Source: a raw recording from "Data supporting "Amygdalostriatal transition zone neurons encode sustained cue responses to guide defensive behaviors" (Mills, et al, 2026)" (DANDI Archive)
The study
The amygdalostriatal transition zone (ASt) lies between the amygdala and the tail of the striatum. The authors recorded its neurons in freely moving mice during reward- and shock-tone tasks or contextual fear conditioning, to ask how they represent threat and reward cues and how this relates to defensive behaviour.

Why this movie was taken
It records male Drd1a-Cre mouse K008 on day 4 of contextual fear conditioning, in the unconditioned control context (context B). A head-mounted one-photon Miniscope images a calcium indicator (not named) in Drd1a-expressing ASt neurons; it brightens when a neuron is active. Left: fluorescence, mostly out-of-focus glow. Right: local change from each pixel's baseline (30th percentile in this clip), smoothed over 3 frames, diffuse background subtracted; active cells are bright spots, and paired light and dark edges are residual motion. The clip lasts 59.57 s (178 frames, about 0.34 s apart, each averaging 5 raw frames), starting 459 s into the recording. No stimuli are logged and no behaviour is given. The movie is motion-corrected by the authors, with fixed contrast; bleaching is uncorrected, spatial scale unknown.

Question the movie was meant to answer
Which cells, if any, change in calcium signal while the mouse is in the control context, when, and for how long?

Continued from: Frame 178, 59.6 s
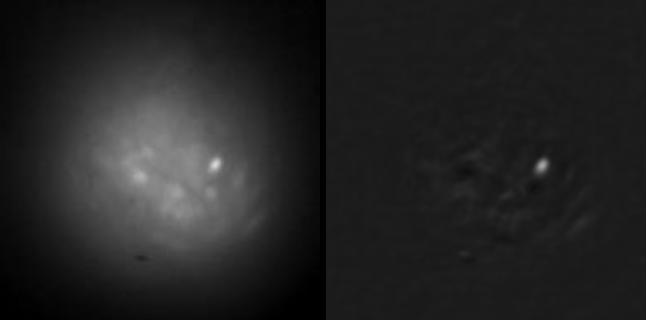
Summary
Drd1a neurons of the ASt probably resemble striatal medium spiny neurons, which stay quiet until converging inputs drive them to fire. Spiking admits calcium, and the indicator stays bright until pumps and exchangers clear it. A small set of cells fires repeatedly. The broad marginal neuron was already active at 0 s and fired again at 36 s; its smaller neighbour fired five brief bursts, near 8, 17, 21, 33 and 40 s. Three cells started together at 8.4 s. Several more began between 12.5 and 14 s, including the opposite-flank neuron, whose large event began near 13.8 s with a tail past 40 s. The lower flank neuron fired at about 19 s and again at 39 s. After a lull from 21 to 29.6 s, an outer-margin cell repeated its event of 10 s. The densest recruitment came at 38–41 s, ending with the upper flank neuron, which fired again at 52.5 s and was still clearing calcium at 59.6 s. In the three largest cells, thin processes converging on the soma lit up with the burst and faded within a few seconds, as dendrites would.

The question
The movie answers this partly. Individual Drd1a neurons do change calcium in the control context, sparsely and mostly at different times. The clearest are the opposite-flank neuron (13.8 s to beyond 40 s; frames 14.1 and 30.6 s), the lower flank neuron (about 19–37 s, then from about 39 s to about 52 s) and the upper flank neuron (a small event at 8.4 s, then 40.4 s to about 52 s, then from 52.5 s past the end; frames 41.1 and 59.6 s). The first marginal cell's first onset is missing (0.0 s). Somatic durations are indicator durations, not firing times; the dendrites suggest dense firing of only about one to three seconds in each large event. Display saturation hides somatic peaks, and motion makes weak or diffuse events uncertain. Relation to behaviour, or to the conditioned context, is not answered.

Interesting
1. Decay differs greatly between cells but repeats within a cell: signals halve in about 1.4 s in the small margin cell, 3–3.5 s in the flank pair's large events and 6–8 s in the opposite-flank neuron. The latter's dendrites went dark by about 21 s, some 20 s before its soma, which argues against persistent dense firing and for calcium load, clearance or indicator level. The difference is fairly certain, its cause is not; the upper flank cell's small event also decayed faster than its large ones. Slice recordings with matched spike trains would test it.

2. The same three cells (upper flank, small margin cell, opposite-flank neighbour) started together at 8.4 s and within about half a second of each other near 40 s, although the first two also fired alone. They may share some input. Two coincidences are weak evidence; cross-correlation across the whole session against shuffled data, then input silencing, would test it.

3. Onsets tend to fall when the tissue shifts, as near 13, 40 and 52.5 s, but in this clip the tendency is only borderline, and in another short recording of this mouse tissue shift did not follow body speed. Movement-related drive is therefore plausible, with low confidence. Aligning traces to accelerometer and video data, with an activity-independent fluorophore as control, would test it.

